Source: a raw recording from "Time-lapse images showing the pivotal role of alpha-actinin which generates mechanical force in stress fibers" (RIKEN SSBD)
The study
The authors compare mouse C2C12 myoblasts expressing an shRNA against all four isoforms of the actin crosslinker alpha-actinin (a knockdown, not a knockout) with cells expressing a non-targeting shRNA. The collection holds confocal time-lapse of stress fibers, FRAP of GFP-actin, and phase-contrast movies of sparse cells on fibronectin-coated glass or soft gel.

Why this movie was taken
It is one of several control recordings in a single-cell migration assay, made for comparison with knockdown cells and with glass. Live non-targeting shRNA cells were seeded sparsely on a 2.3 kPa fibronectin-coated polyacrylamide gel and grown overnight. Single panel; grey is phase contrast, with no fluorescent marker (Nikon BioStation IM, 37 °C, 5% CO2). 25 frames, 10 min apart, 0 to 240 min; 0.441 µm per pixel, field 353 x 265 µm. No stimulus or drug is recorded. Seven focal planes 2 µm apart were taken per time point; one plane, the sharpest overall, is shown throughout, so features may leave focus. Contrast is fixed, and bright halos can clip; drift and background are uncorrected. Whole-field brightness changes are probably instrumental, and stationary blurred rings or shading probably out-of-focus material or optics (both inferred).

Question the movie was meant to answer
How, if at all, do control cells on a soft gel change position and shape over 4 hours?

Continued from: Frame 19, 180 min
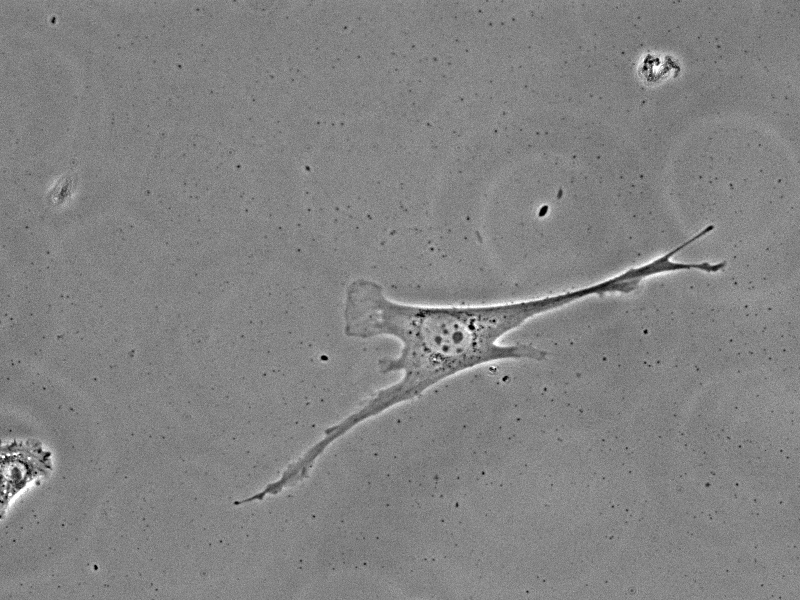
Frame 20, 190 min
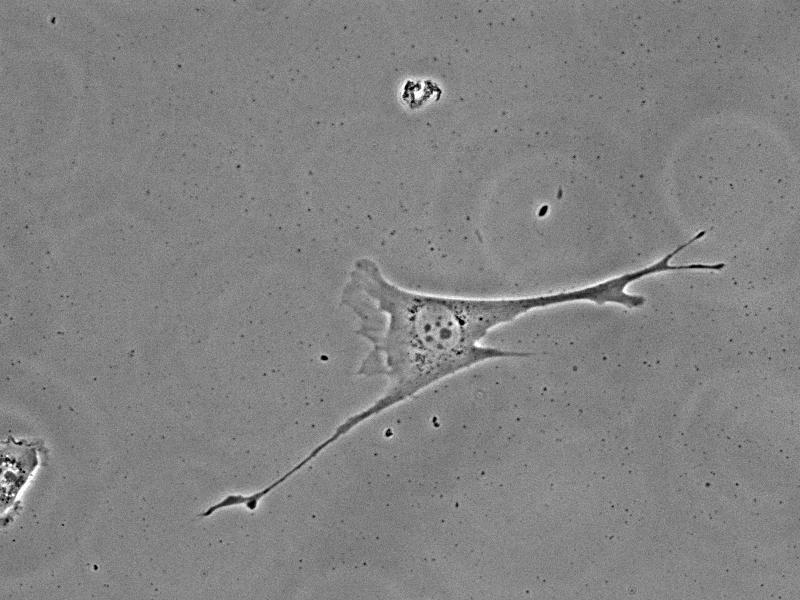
The myoblast keeps following its new front, which mainly widens and advances only at its far corner. The back-corner fan and the cleft beside it are bridged by a thin, scalloped lamella roughly twice as broad, about 50 µm across, and the nucleus moves another 4 µm toward it. The fan's far corner gains about 9 µm, the rest of the outer edge almost nothing, and a bright inner boundary separates the sheet from the thicker body, so actin polymerization is probably spreading membrane sideways between contacts, with the body still to fill in behind. The nucleus also turns by another 25° or so, about 100° since 150 min; in other cells actomyosin can rotate the nucleus (PMC12387757), and off-centre pulling here is one possible cause.

The long process re-extends about 16 µm as its shaft thins again and a dark swelling forms behind the tip. The grip failure I suggested at 180 min was therefore temporary or local.

The old front weakens as a tail: one point withdraws about 5 µm, the other holds but thins, and the spur narrows to a needle. Yet the shaft's ruffled lobe grows into a blunt side branch about 9 µm farther out, so this end still protrudes. The cell stretches again, with its rear unreleased.

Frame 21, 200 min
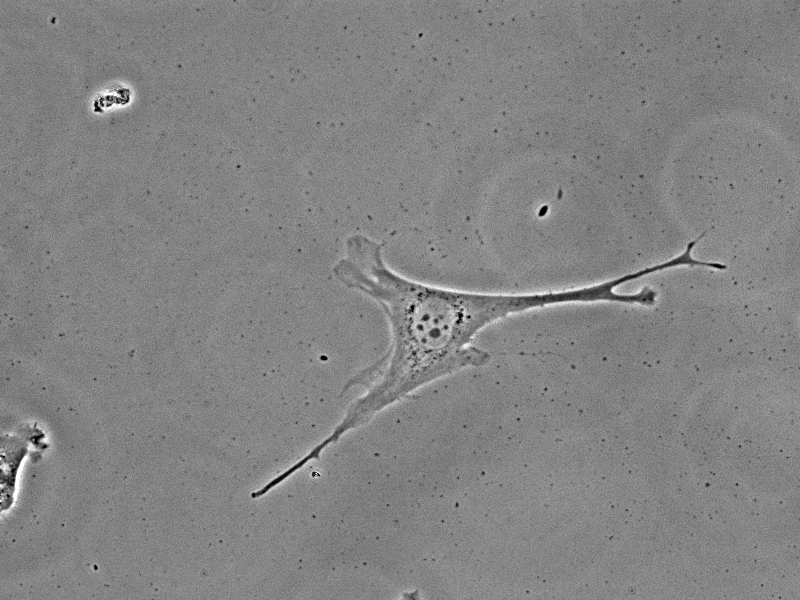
The myoblast loses most of its widened front within 10 minutes and is now pulling in its long process, so the sideways spread at 190 min did not mature into stable adhesion. The lamella's middle collapses by roughly 20 µm to a smooth, inward-curving margin, as at 170 min, leaving a thin lobe near the long process. The back-corner fan alone persists, reaching about 10 µm farther, yet the nucleus moves only about 3 µm. Probably few frontal contacts carry traction, while tension pulls the unsupported edge inward. The nucleus instead turns by nearly 40°, its largest single turn of this reversal, so force is still reaching it without carrying it forward.

The long process's tip draws back about 24 µm, losing its flare and swelling to become a plain, bead-ended rod with a thicker base. Its grip was therefore only briefly renewed, and contraction probably exceeded it.

The needle-like spur shortens to a blunt lobe, leaving a beaded thread on the gel, probably a retraction fiber. The old front still holds: one point thins, the other stays put, and the side branch gains about 7 µm with a ruffled tip.

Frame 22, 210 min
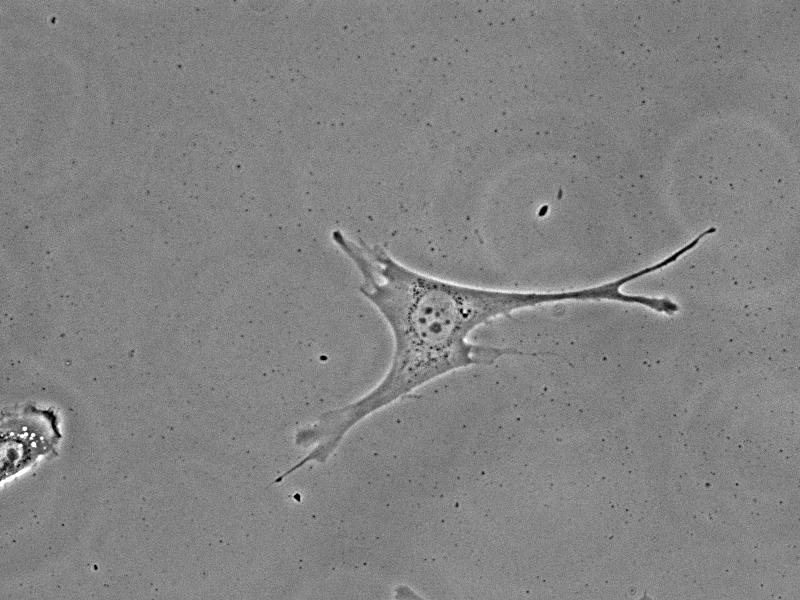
The myoblast loses its last broad front and now pulls on narrow arms around a nearly motionless nucleus, so its reversal stalls again. The back-corner fan collapses, leaving a split, dark-tipped arm whose longer prong reaches about 7 µm beyond the old fan edge. Probably a few adhesions at that tip held while the membrane between them withdrew. The thin lobe near the long process also vanishes into a smooth, inward-curving margin, consistent with tension between anchored corners.

The long process draws in another 12 µm or so and its end thins to a spike, yet a flat paddle opens beside it, so this arm still protrudes while shortening. The old front is rearranged: its point nearer the side branch withdraws, the other becomes a slender rod, and the side branch gains about 10 µm. It therefore remains an active, anchored end rather than a releasing tail.

The neighbour's body moves back into the field behind a folded ruffle, with phase-bright vesicles, again possibly macropinosomes, beside its nucleus.

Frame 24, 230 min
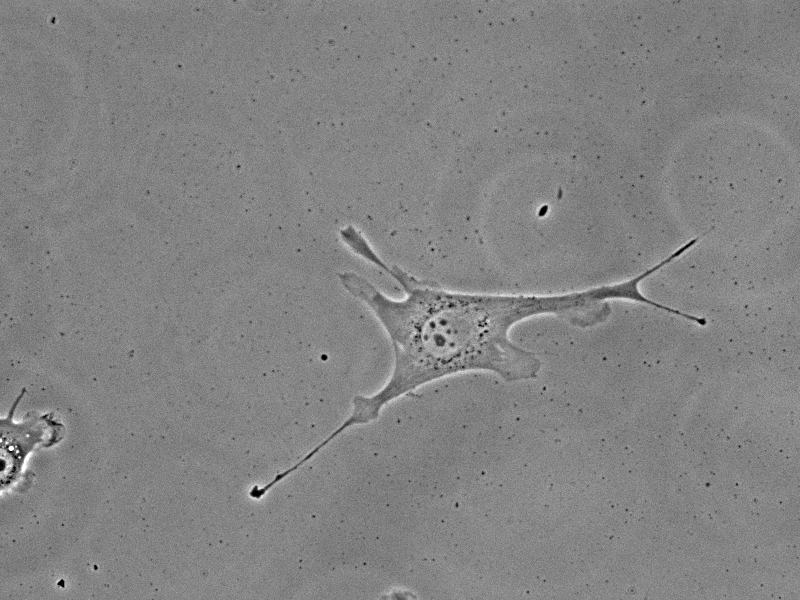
The myoblast turns back toward its old front, so the stalled reversal becomes a second, tentative change of direction. The spur beside the nucleus opens into a thin lobe by 220 min, then a wider fan about 18 µm farther out, along its former thread. Membrane fills much of the notch beside it, and the nucleus moves about 5 µm that way, mostly after 220 min. Retained fiber contacts probably gave new actin growth a foothold. A flat lobe also spreads along the shaft.

The opposite side keeps its grip. The back-corner arm's prongs briefly merge into a sheet, then separate into a stalked paddle and a blunt lobe. The long process regains about 10 µm but thins to a strand with a dark end, its paddle gone. At the old front, the rod withdraws about 9 µm along a fine thread while the side branch gains 14 µm, so the cell still pulls against itself.

The neighbour retracts to spikes, then re-forms a ruffled lobe.

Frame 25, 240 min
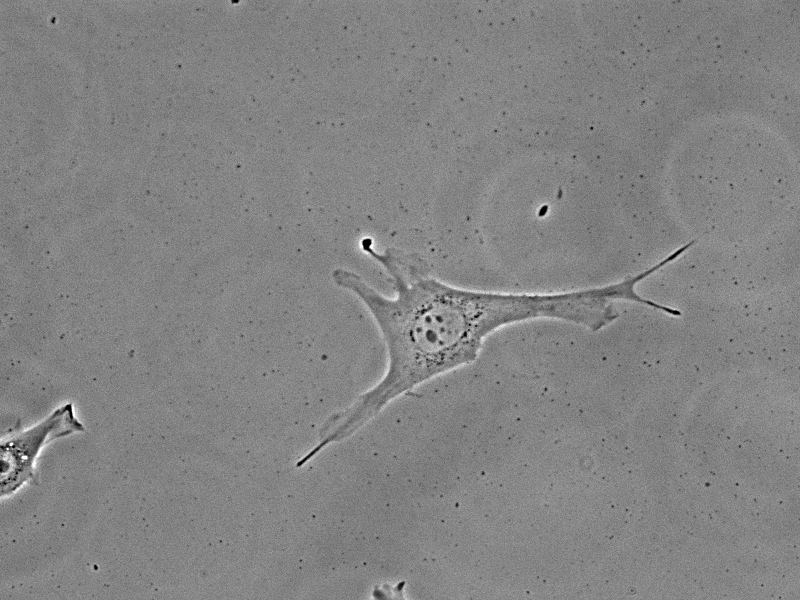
The myoblast abandons the turn toward its old front: the wide fan beside the nucleus collapses by about 27 µm to a stubby corner, so the retained contacts I credited at 230 min did not secure it. The nucleus moves back about 4 µm toward the back corner, returning most of its last step.

The long process draws in about 23 µm, its dark end becoming a plain rod as a broad, streaked sheet fills the shaft behind it. Probably its grip failed under contraction and slack membrane re-spread as tension eased. At the back corner, the paddle shrinks to a haloed bead while thin membrane opens beside its stalk and the blunt lobe holds. The old front's side branch loses about 11 µm, but its rod stays anchored and the shaft lobe fills into a pointed corner.

The neighbour forms a single arm with a folded tip about 8 µm farther out.

The main cell ends multipolar, having changed direction repeatedly, with protrusion vigorous but seldom durable. This one control cell cannot show what alpha-actinin or gel softness contributes.

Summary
A myoblast crawls when actin polymerization pushes out a front, integrins grip fibronectin, and actomyosin contraction pulls the body forward as the rear releases. This cell protruded vigorously but rarely completed that cycle. From 0 to about 130 min it lost its hair-thin corner (by 30 min) and a blade-like arm (70 min), and its nucleus moved roughly 50 µm toward two competing fans. The long process kept gripping and extending, so the cell stretched from about 165 µm to about 265 µm at 140 min. The front then collapsed and the nucleus slipped back, jumping 14 µm at 160 min toward a new lamella on the former rear. That sheet failed at 170 min, re-formed by 190 min and failed again at 200 min. A turn toward the old front at 230 min was abandoned by 240 min. From 150 to 240 min the nucleus also turned about half a circle in one sense; actomyosin can rotate nuclei in other cells (PMC12387757), but the cause here is unknown. Probably fans outgrew durable adhesion while opposed, anchored ends held the body back; neither adhesion nor force was imaged.

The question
The movie answers this clearly for one cell, but only partly for control cells in general. The nucleus moved outward until about 130 min, reversed from 140 to 190 min, then hovered near the back corner. Its path was about 120 µm, but net displacement was only about 25 µm (compare 0, 140 and 240 min). Shape went from multipolar and about 165 µm long (0 min) to a stretched, nearly bipolar form (140 min), then back to a multipolar form of about 200 µm (240 min). The neighbour also reversed, but it is often cut off by the field edge. Nuclei of two other control cells on this gel also ended only about 15–20 µm from their start, one after shuttling back and forth, the other while stretching nearly in place. Without a quantified comparison with knockdown or glass, no effect of alpha-actinin or stiffness can be inferred.

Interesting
1. The cell left dark material on the gel. The larger remnant from 70 min stayed put until 240 min, whereas the side process's bulb slid about 10 µm bodyward (120–160 min) and vanished by 170 min, so it was probably reeled in. The remnant could be a torn adhesion site; at roughly 5–8 µm long and present within 10 min, it is larger and faster-forming than typical migrasomes, which are about 0.5–3 µm and take hours (PMC11473597). I am confident of the deposition but not of its identity; membrane dye, integrin and tetraspanin-4 labelling would test it.

2. The long process repeatedly thinned, swelled and beaded (120–200 min) while its tip extended or slipped. This could reflect travelling actin waves, tension-driven pearling or local refilling. The shape changes are clear, the cause is not. Lifeact imaging every few seconds, with myosin II or Arp2/3 inhibition, could separate these.

3. Broad fans often collapsed within 10–20 min into spikes, and some regrew between or along them (90–100 and 220–230 min). Spikes may retain adhesions that guide new protrusion, although the 230 min fan also failed. In fibroblasts on 7.4 kPa gels, cell edges lack stable adhesion and ruffle, and filopodial adhesions locally steady the lamellipodium (PMC4167701). My confidence is moderate for the pattern and low for guidance. Paxillin imaging with traction force microscopy, plus laser cutting of spikes, would test it.

